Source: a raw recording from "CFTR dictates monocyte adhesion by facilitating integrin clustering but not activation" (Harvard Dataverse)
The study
The authors ask how the chloride channel CFTR, which is mutated in cystic fibrosis, affects integrin-dependent adhesion of monocytes. The flow-chamber recordings cover three experiment days, with or without the chemokine CCL2 and with 0, 10 or 50 µM CFTR inhibitor.

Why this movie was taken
It is one of many fields recorded to compare these conditions. This field has no inhibitor and no CCL2 (the latter inferred from the folder label NA, 'Vehicle' in the authors' sheets). The monocytes' source is not recorded for this assay; other folders use human blood monocytes. The paper describes a chamber coated with P-selectin and ICAM-1. Imaging is transmitted light with DIC-like relief; nothing is fluorescently labelled, so integrins cannot be seen. Dark bands at top and bottom appear to be the channel walls. Flow runs right to left (inferred). Single panel, 512 x 512 px, about 0.97 µm per pixel (inferred); 30 raw frames 0.1 s apart, 0 to 2.9 s (rate inferred, no printed clock), without registration or shading correction. Shear stress and time since flow began are unknown; cell density differs between fields. 'Adherence' names the assay, not each cell's behaviour.

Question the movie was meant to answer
Without CCL2 or inhibitor, which cells stay in place under flow and which move, and how far, over about 3 s?

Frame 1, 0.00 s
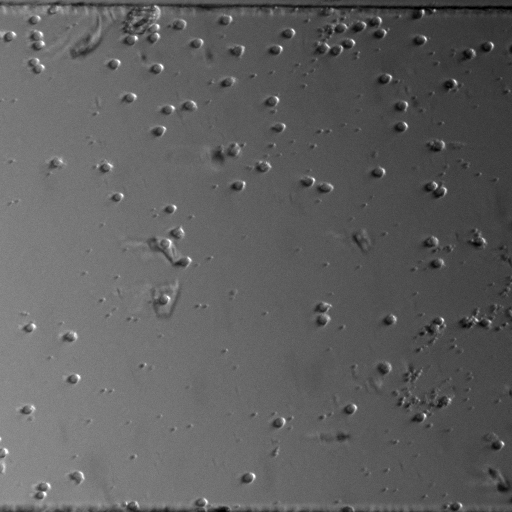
Monocytes are being tested on a chamber floor that stands in for inflamed endothelium, reported to be coated with P-selectin and ICAM-1. In other work, monocyte PSGL-1 forms brief bonds with P-selectin that break and re-form under shear, so the cell tethers and rolls. The β2 integrins LFA-1 and Mac-1 hold ICAM-1 firmly after inside-out signalling, for example from CCL2 through CCR2, which both shifts them from bent to extended, higher-affinity forms and gathers them into clusters. In neutrophils, P-selectin alone can activate β2 integrins close to ligated PSGL-1 within less than a second (PMC9692129), so basal integrin binding is possible without chemokine. The study asks how CFTR affects integrin-dependent adhesion; published work on CFTR-deficient monocytes reports a clustering defect with activation intact (PMC13685610). With neither CCL2 nor inhibitor here, this field shows baseline adhesion.

At this moment several dozen cells, roughly 12 µm across, lie in focus near the floor, mostly singly with some pairs and small groups. Most are compact and rounded, with little sign of the flattening that follows sustained integrin engagement, so they are probably rolling, recently arrested or only loosely held. Several carry much smaller bodies that also form clusters, perhaps platelets or cell fragments; these could bridge cells to the surface or to each other. A few blurred objects lie outside the focal plane. One frame cannot separate arrest from slow rolling; displacement over the next 3 s will.

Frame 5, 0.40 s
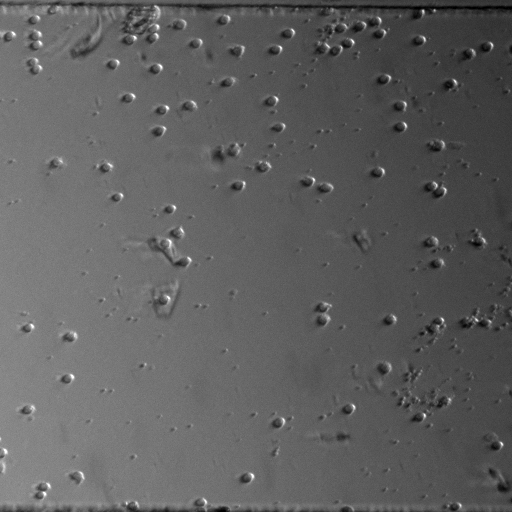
The monocytes already differ in how firmly the floor holds them: many stay put, others creep downstream. The two fastest, one in the upper left group and one in the lower left, each advance about 5 to 6 µm, or roughly 14 µm/s. Several others, including a touching pair, shift only about 1 to 3 µm. All go in the inferred flow direction while small surface-bound bodies stay fixed, so this is not stage drift.

Such slow travel fits rolling on P-selectin, with PSGL-1 bonds probably releasing at the trailing edge as new ones form in front, though rotation cannot be seen and sliding is not excluded. Others do not measurably move, notably several carrying small bodies, which could add anchorage. Without added CCL2, they may be held by basal integrin–ICAM-1 binding or by longer-lived selectin bonds; 0.4 s is too short to call them arrested.

The blurred objects also stay fixed, so they are not cells drifting freely in the stream.

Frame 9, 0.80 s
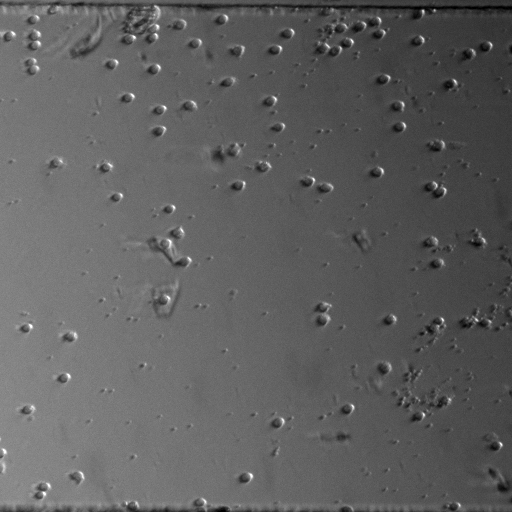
The monocytes keep the same spread of holding strengths, with slow, uneven travel beside firm holding. The lower-left cell that moved fast before still leads, but now covers only about 3 µm, or roughly 8 µm/s rather than 14. Such a change in pace fits rolling in which the number of load-bearing PSGL-1–P-selectin bonds fluctuates, though one interval is too little to show a trend. Many others, including several along the upper side, creep downstream by about 1 to 2 µm.

The touching pair at the upper left advances unequally: its lower member gains about 3 µm, the upper one nearer 2, so the pair swings slightly without separating. Each cell probably has its own grip on the floor, with contact between them loosely coupling their motion.

The cells bearing small bodies, and some smooth ones too, still show no measurable shift after 0.8 s, so attached bodies are not required for holding. At 0.8 s an untethered cell, or a similar-sized particle, shoots through the upper field at 3 mm/s or more, a faint streak probably above the floor. The creeping monocytes move hundreds of times slower, so adhesion must be braking them. None of them visibly lets go or spreads.

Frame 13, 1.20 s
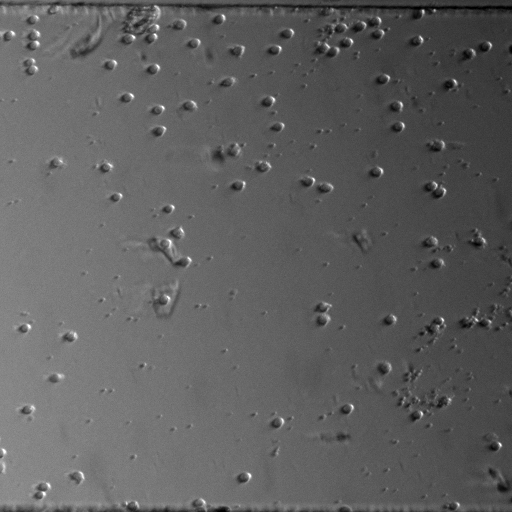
One monocyte's grip on the floor has just given way, but only partly. The lower-left leader crept only about 4 µm over the first 0.3 s, then jumped roughly 5 µm in the last 0.1 s, about 45 to 50 µm/s, and its outline is smeared along the flow, as expected if it moved during the exposure. The abrupt change suggests that a few load-bearing bonds, probably PSGL-1–P-selectin, broke faster than new ones formed. In neutrophils, breakage of a single membrane tether produces such a forward microjump (PMC4928115).

A truly free cell sets the comparison: between 1.1 and 1.2 s one streaks along the upper wall at about 2.4 mm/s, some 50 times faster than the leader's jump. The leader is therefore still braked, though this frame cannot tell whether it will settle or be swept away. The passing cell runs over the upper-right cluster and dislodges nobody.

The leader's neighbours did not surge, so a field-wide rise in flow is unlikely and the failure looks local. Several monocytes along the upper side gain about 1 to 3 µm, while many still do not measurably move. The upper-left pair now advances only about 1 µm with both members nearly in step, so its earlier unequal motion was not sustained.

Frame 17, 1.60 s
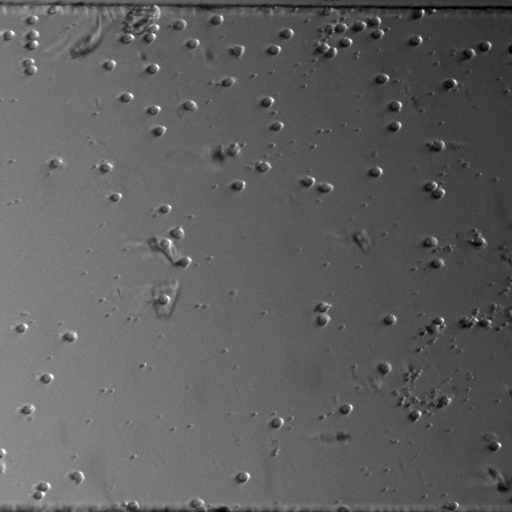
The runaway monocyte has regained its grip on the floor. The lower-left leader carries on about 3 µm in the first 0.1 s, then settles to a roughly even 17 µm/s, near its pace before the slip, and its outline sharpens again. It was therefore not swept away: new bonds, probably PSGL-1–P-selectin, formed about as fast as old ones broke, restoring slow travel without arrest. A surge followed by recapture fits selectin rolling better than smooth sliding, although rotation still cannot be seen.

Other grips loosen briefly and separately. A cell just above the central-left group gains about 3 µm, mostly in the middle 0.2 s, while its nearest neighbours stay fixed. A cell in the upper-left group covers about 4 µm and another near the left edge about 3 µm, both more steadily. In the touching pair at the right, the lower member shifts about 1 µm while its partner stays, so the two cells are anchored unequally.

Another free cell runs along the lower wall at about 2 mm/s without being captured, so tethering from the stream is not automatic. Many monocytes remain held with neither CCL2 nor visible new spreading, consistent with basal adhesion, but integrin and selectin holding cannot be separated here.

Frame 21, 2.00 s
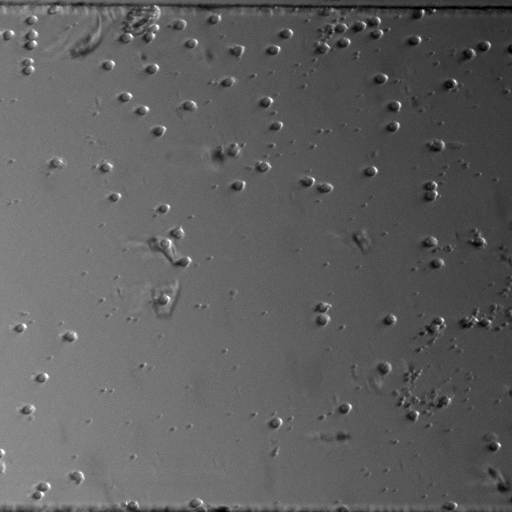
Two monocytes lose the floor completely, and one of them is apparently knocked off. In the upper-right cluster, a cell that had crept against its neighbour is gone by 1.8 s, and a streak runs downstream from its place at about 2 mm/s. No cell is seen arriving to hit it, so its own bonds probably failed. The low-central cell had been creeping at 3 to 4 µm/s when a free cell, closing at about 2 mm/s, reached it at 1.9 s; by 2.0 s it has left and two tracks run downstream. Collision, or the passing cell's push on the fluid, probably supplied a load its bonds could not carry.

Other failures are partial. In the upper-left group, one cell barely moves for 0.1 s, then travels about 10 µm in the next 0.3 s, around 35 µm/s, while neighbours a few cell widths away stay nearly still. That is still only about 2% of free speed, so bonds, probably PSGL-1–P-selectin, are slowing it. The leader averages roughly 12 µm/s.

At the right, the lower member of the touching pair jumps about 5 µm within 0.1 s, then nearly stops alongside its held partner, suggesting bond failure and recapture, with cell–cell contact perhaps acting as a pivot. The upper-left pair swings similarly but more slowly, so its unequal motion has resumed.

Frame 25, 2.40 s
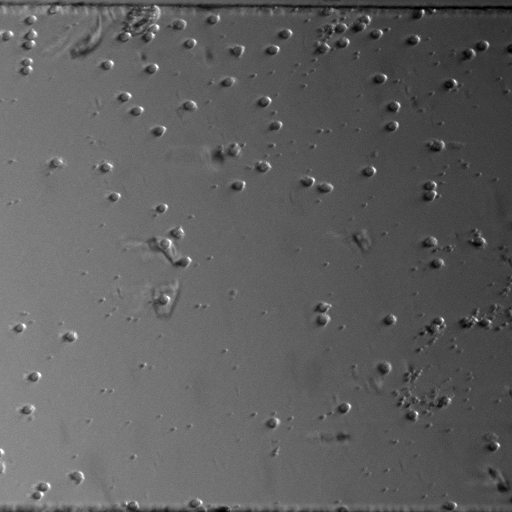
The monocytes' weaker grips are still slipping and catching, without becoming firm arrest, and another passing cell appears to trigger one slip. In the upper-right cluster, a monocyte that had held almost still for 2 s edges forward by about 1 µm, then jumps nearly 8 µm between 2.2 and 2.3 s, just as a free cell streaks along its line at about 2.4 mm/s. It veers slightly toward the wall and stops beside a nearly still neighbour. The passing cell probably tore its remaining bonds, and the neighbour then obstructed it, though the two need not have bonded.

The lower-left leader covers about 7 µm: slow at first, fastest between 2.1 and 2.2 s (roughly 30 µm/s), then almost stopped in the last 0.1 s. No free cell passes it, so its stops and starts are its own. The brake probably reflects newly formed PSGL-1–P-selectin bonds taking the load, but so short a pause is not arrest. The cell that slipped in the upper-left group now moves more evenly, about 5 µm or 13 µm/s, consistent with partial recapture.

A low-central cell slides about 3 µm, mostly in the last 0.1 s, as a further free cell approaches it; cause and coincidence cannot be separated. The right-hand pair creeps 1 µm or less. Most other cells hold or creep less than 2 µm, and none visibly spreads.

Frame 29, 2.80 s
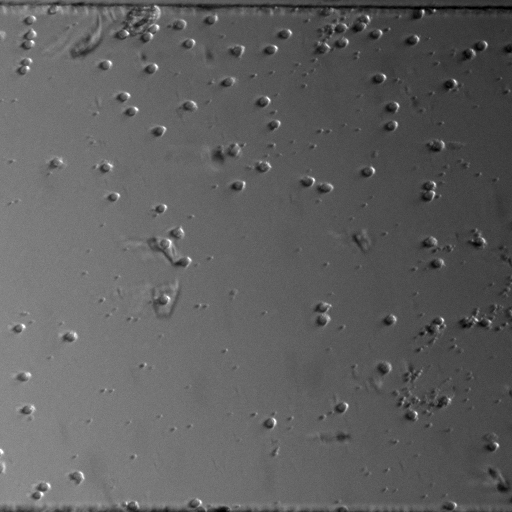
The lower-left leader's brief catch has failed, so its pause was transient and not the start of arrest. It creeps about 1 µm over the first 0.1 s, then covers 9 to 10 µm in the remaining 0.3 s, around 30 µm/s. The few bonds taking the load, probably PSGL-1–P-selectin, seem to have broken faster than they were replaced. Summing the notes, it has travelled roughly 50 µm in 2.8 s without holding firmly.

The cell that slipped in the upper-left group continues at about 12 µm/s, supporting partial recapture. Beyond it, the lower member of the touching pair gains about 3 µm against 1 µm for its partner. Two low-central cells each move about 3 µm, and a cell near the upper-left corner passes almost out of view downstream.

Many others, including most cells bearing small bodies and those in the central-left group, still hold. Without added CCL2, loose travel and short-term holding thus coexist; stable integrin-mediated arrest cannot be established over 2.8 s.

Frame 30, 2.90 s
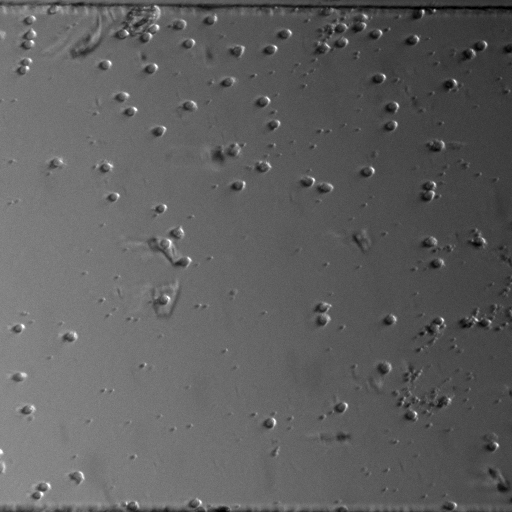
The weakest monocyte grip is still failing as the recording ends. The lower-left leader advances another 4 to 5 µm in 0.1 s, about 45 µm/s, faster than its preceding 30 µm/s, and its outline is stretched along the flow as expected from motion during the exposure. Its load-bearing bonds, probably PSGL-1–P-selectin, are apparently not being replaced fast enough. Yet it stays in focus near the floor and moves about 50 times slower than free cells in this field, so it is still held in part; whether it will recover or let go is unknown.

The cells just above and below it move less than 1 µm, again pointing to a local failure rather than a flow surge. In the upper-right cluster, the monocyte stalled beside its neighbour jumps about 2 to 3 µm past it and blurs, so that stop was not arrest either. In the upper-left group, the cell that slipped earlier gains only about 1 µm, continuing its slower travel.

Over 2.9 s, without CCL2 or inhibitor, the leader covers roughly 54 µm, several cells move intermittently, and many hold without visible spreading. That shows varied baseline grip, but cannot separate selectin from integrin holding or reveal CFTR's role.

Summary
In other work, monocytes roll on P-selectin through short-lived PSGL-1 bonds and arrest when activated, clustered β2 integrins bind ICAM-1. Here, with neither CCL2 nor inhibitor, the monocytes grip the floor to very different degrees. Many hold throughout, while others creep downstream at a few µm/s. A few slip and catch. The lower-left leader surges at 1.2 s, steadies by 1.6 s, nearly stops at 2.4 s, then surges again to 2.9 s, covering about 54 µm. An upper-left cell breaks loose before 2.0 s, then slows, covering about 37 µm. Neighbours stay put during these slips, so individual bond clusters are probably failing, not flow surging. Free cells streak past at about 2 mm/s or more, so even the leader, averaging 18 µm/s, is slowed about a hundredfold by adhesion. Two monocytes detach completely: an upper-right cluster cell by 1.8 s with no visible hit, and a low-central cell by 2.0 s as a free cell reaches it. No monocyte visibly spreads, is captured from the stream, or converts from travel to lasting arrest.

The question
The movie answers this largely for displacement. Of about 75 monocytes tracked from 0.00 to 2.90 s, some 43% move less than 2 µm, including about three quarters of those in the middle of the channel and most of those carrying small bodies. About half, especially toward the upper side, travel 4 to 15 µm. The leader and the upper-left cell go much farther, and the lower member of the right-hand pair moves about 11 µm. The fastest travel is uneven. Two other fields of the same condition also mix holding and travelling cells. Distances depend on the inferred scale, and speeds also on the inferred frame rate. Three seconds cannot establish stable arrest, distinguish integrin from selectin holding, or show what CFTR does.

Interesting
Passing cells seem to test the grip of held ones. One free cell reaches the low-central monocyte just before it detaches, and another runs along the line of an upper-right monocyte as it jumps nearly 8 µm. Others, including one along much the same line at 1.1 s, move nobody, perhaps because they travel higher. Confidence is high for the coincidence and moderate for the cause. Vary cell density at constant shear, or image from the side, and count detachments with and without a passer. If confirmed, cell density would bias adhesion counts.

The right-hand pair swings from oblique to nearly across the flow as its lower member advances and its partner holds. Cell–cell contact may tether a poorly anchored monocyte. Confidence is high for the swing and low for the tether, because simple obstruction is possible. Block L-selectin or PSGL-1 and track pairs at higher frame rate.

Holding cells are common in the middle of the channel, while creeping cells predominate toward the upper side. Monocytes carrying small bodies also mostly hold, perhaps because platelets bridge them to the floor, although smooth cells hold too. Patchy ligand or local shear could equally bias apparent adhesiveness. Confidence is low from one field. Label CD41, image fluorescent ligand, map flow with beads, and repeat with blocking antibodies against P-selectin or β2 integrin.

